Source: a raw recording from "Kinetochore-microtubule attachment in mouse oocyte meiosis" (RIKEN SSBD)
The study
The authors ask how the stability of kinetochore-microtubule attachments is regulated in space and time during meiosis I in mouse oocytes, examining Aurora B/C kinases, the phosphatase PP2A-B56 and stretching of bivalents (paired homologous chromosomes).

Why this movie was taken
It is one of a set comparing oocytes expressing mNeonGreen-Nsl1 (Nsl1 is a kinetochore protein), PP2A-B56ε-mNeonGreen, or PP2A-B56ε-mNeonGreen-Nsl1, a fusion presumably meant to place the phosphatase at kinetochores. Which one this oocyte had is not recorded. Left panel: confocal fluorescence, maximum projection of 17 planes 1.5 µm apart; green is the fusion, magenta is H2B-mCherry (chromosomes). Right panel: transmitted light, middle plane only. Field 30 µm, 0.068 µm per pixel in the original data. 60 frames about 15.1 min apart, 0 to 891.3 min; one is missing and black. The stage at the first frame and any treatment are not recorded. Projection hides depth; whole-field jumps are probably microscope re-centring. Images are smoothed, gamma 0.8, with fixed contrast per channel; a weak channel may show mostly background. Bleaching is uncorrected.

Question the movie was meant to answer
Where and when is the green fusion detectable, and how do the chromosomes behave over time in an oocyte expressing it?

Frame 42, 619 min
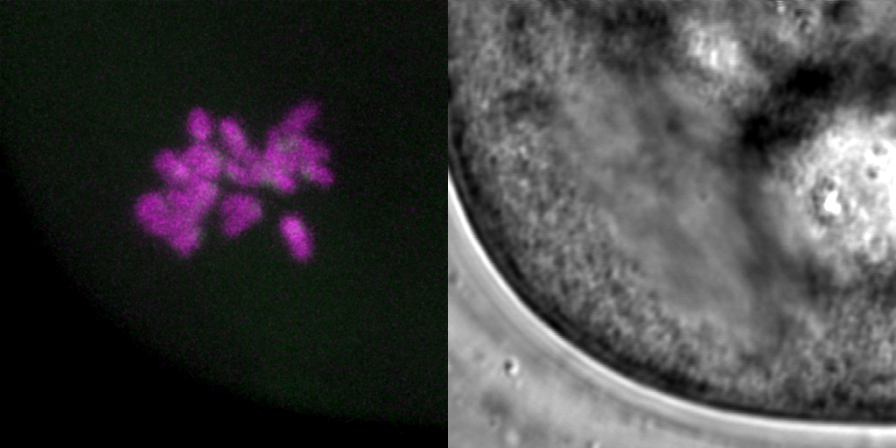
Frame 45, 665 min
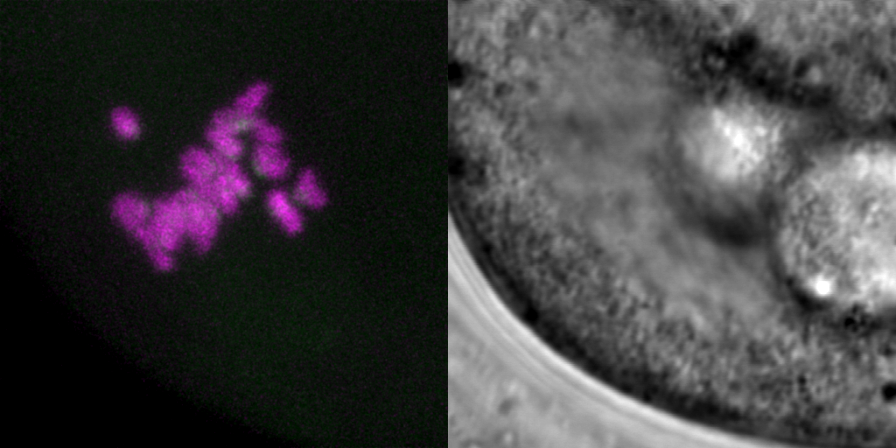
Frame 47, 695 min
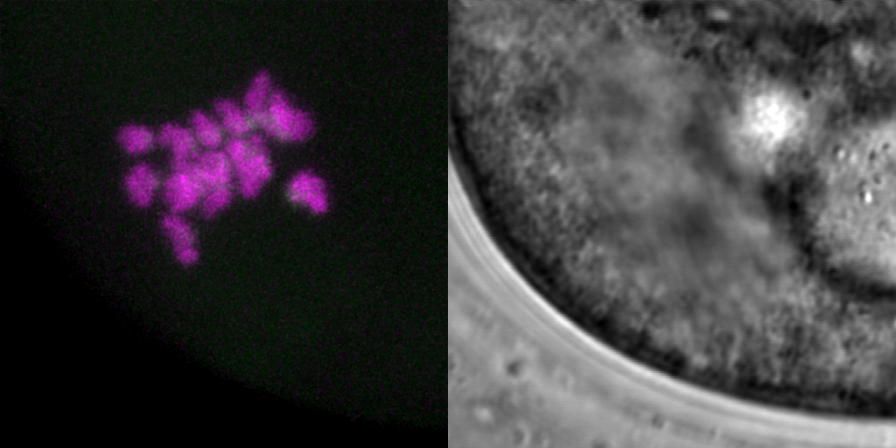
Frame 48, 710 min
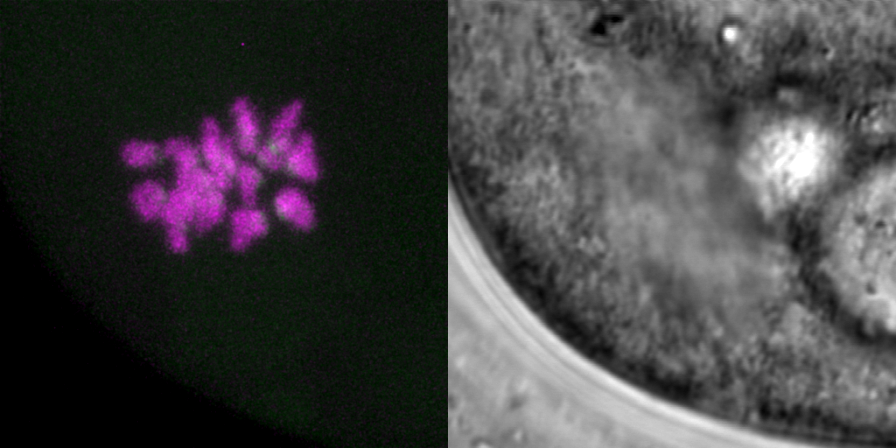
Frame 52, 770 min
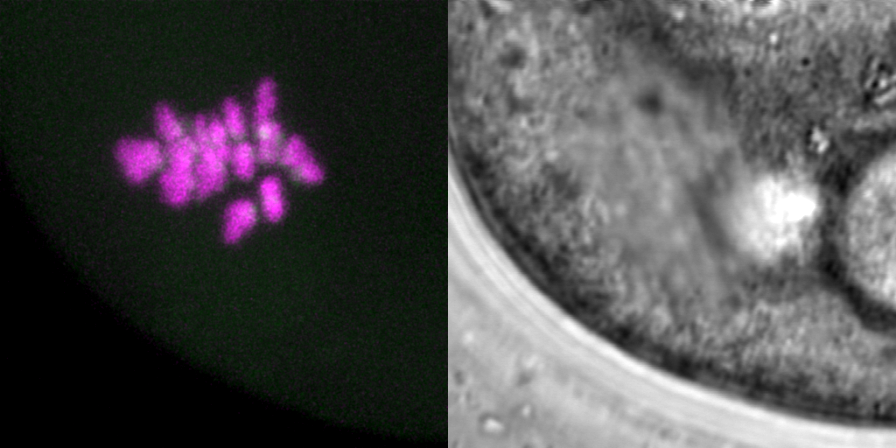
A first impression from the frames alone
One or two dyads may be chronic stragglers on the same face of the plate, instead of many dyads leaving and rejoining. The notes describe repeated excursions by changing dyads. Across the sheets, however, a separate dyad lies beyond the same face and near the same end of the band at 619, 634, 650, 665, 680, 695, 710, 770 and 786 min. One still projects there at 801 and 831 min. The first of these is probably the outer half of the two-lobed body seen at 544-574 min. It carries fusion at its group-facing end, so a marked kinetochore is present. Balanced dyads should oscillate or congress. A dyad parked on one side for about 3 h suggests one-sided (syntelic or monotelic) attachment that is not corrected. Excess kinetochore phosphatase could cause that by opposing Aurora B/C, but the construct is unknown. Identity across 15 min gaps is inference.

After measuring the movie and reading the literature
Two chromosomes project from the plate in turn
In one maturing mouse egg, two different chromosomes in turn appear a few micrometres off one side of the chromosome plate over nearly four hours, but the flattened image cannot tell whether they truly left it.

The first reader proposed that one or two dyads are chronic stragglers on one face of the meiosis II plate, perhaps held there by one-sided attachment.

What cannot be shown comes first. There is no 3D stack, so a dyad at the rim of a tilted or curved plate could appear beyond it in the maximum projection. I tried to show the plate was edge-on from fibre texture in transmitted light, but cytoplasm outside the spindle gave equal coherence, so that test fails. The named face is not clearly favoured: it reaches farther in 10 of 15 rows (p 0.23-0.33), and 0 of 3 in frames 49-51.

The bodies themselves are real. After anaphase I (about 350-380 min) the egg forms an open rosette at 483-529 min, which then turns. Dyad A, already at the rosette's rim, lies 3.9-5.9 um from the plate centre in frames 42-48, comes to 1.9 um at 725 min, goes out to 3.4-3.8 at 740 and then stays near 3. Dyad B is the outermost body from 770 to 831 min, at 4.3-5.2 um. The two are visible together in frames 48-53, and 5 of 5 links support separate identities: 0.4-2.1 um steps, against 2.6-4.9 if swapped. So this is two dyads in turn, not one parked for three hours, partly meeting the reader's own refutation test. At least one more dyad leaves the opposite face at 664 min and returns by about 710. Everything looks merged by 861-891 min.

The syntelic reading lacks support. A's green end faces the plate in 16 of 16 frames, where a chromosome hauled to the near pole should lead with it (inference). But B does so in only 8 of 12, and in the en-face movie L3 21 of 22 isolated bodies also face inward, so the orientation is ordinary geometry and decides little.

L11 and L7 have more widely isolated meiosis II chromosomes (gaps over 2 um in 21 of 37 and 14 of 47 frames; 1 of 15 here; 4 of 27 in en-face L3), but constructs are unrecorded and these were not tracked.

The nearest paper, PMC6680117, reports large prometaphase II excursions that resolve in 70 +/- 20 min; only the longer duration in one egg, in projection, is left. Misalignment after Aurora B/C inhibition is published (PMC11442388). The source paper's text was unavailable; its abstract concerns meiosis I.

Verdict: slow or unstable alignment is slightly better supported than a projection effect (about 50% against 35%). Cause untested, interest low.

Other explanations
1. Rim dyads of a tilted or curved plate, shown beyond it by projection: 35%. For: A is already a rim dyad in the rosette of frames 33-36; the plate turns in frames 36-42; the en-face control gives the same inward-facing kinetochores (21 of 22) and similar gaps. Against: displacements of 4-6 um from a narrowed band.
2. One chronic straggler for about 3 h: 5%. Against: two bodies together in 6 frames, 5 of 5 links keep identity.
3. Uncorrected syntelic attachment from excess kinetochore phosphatase: 5%. A's kinetochore end faces the plate in 16 of 16 frames, whereas a pole-pulled dyad should lead with it (inference). This is weak, since en-face plates look the same and B is mixed (8 of 12). Monotelic attachment is untested.
4. Single chromatids: unlikely for A, which is among the brighter bodies (447-630 units outside split segments; rosette bodies 140-464 in frame 36); not excluded for two small outliers (243-315) at 664-710 min. Different masks make this rough.
5. Crowding by the droplet beside that end of the spindle, or light and culture stress: untested.

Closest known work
PMC6680117 (passages opened), nearest: Kouznetsova 2019, 3D tracking of mouse meiosis II. Same: chromosomes move 6-7 um, a few up to 15 um, from the centre in prometaphase II, then congress. Differs: congression takes 70 +/- 20 min and metaphase II maximum centromere distance is 1.9 +/- 0.6 um; here projected bodies remain 4-5 um off (centroid, not centromere) until about 830 min, some 390 min after chromosomes individualise. Only this longer duration, in one egg and in projection, is left as new.
PMC11442388 (passages opened): Kouznetsova 2024; misalignment at metaphase II after Aurora B/C or haspin inhibition, and single chromatids that oscillate or realign. Differs: drugs and Sycp3 nulls, no phosphatase fusion.
PMC7072534 (passages opened): review of PP2A-B56 in meiosis I, no meiosis II outliers in passages read.
PMC7787666 (search abstract only): PP2A-B56 and congression in C. elegans meiosis I.

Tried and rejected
Transmitted-light fibre direction as proof of an edge-on plate: rejected, because control cytoplasm gives equal coherence. Face bias: not significant. Isolated-body counts as a measure of misalignment: also fire in the en-face plate of L3. Single-frame plate axis: jumps between about 44-46 and 7 degrees, so several windows were compared. Watershed counting of dyads: unreliable once the array compacts. Orientation counts in L11 (36/45) and L7 (42/50) toward the group include bodies of uncertain axis and depth; along the plate normal they fall to 27/45 and 31/50. Integrated H2B does not settle chromatid number.

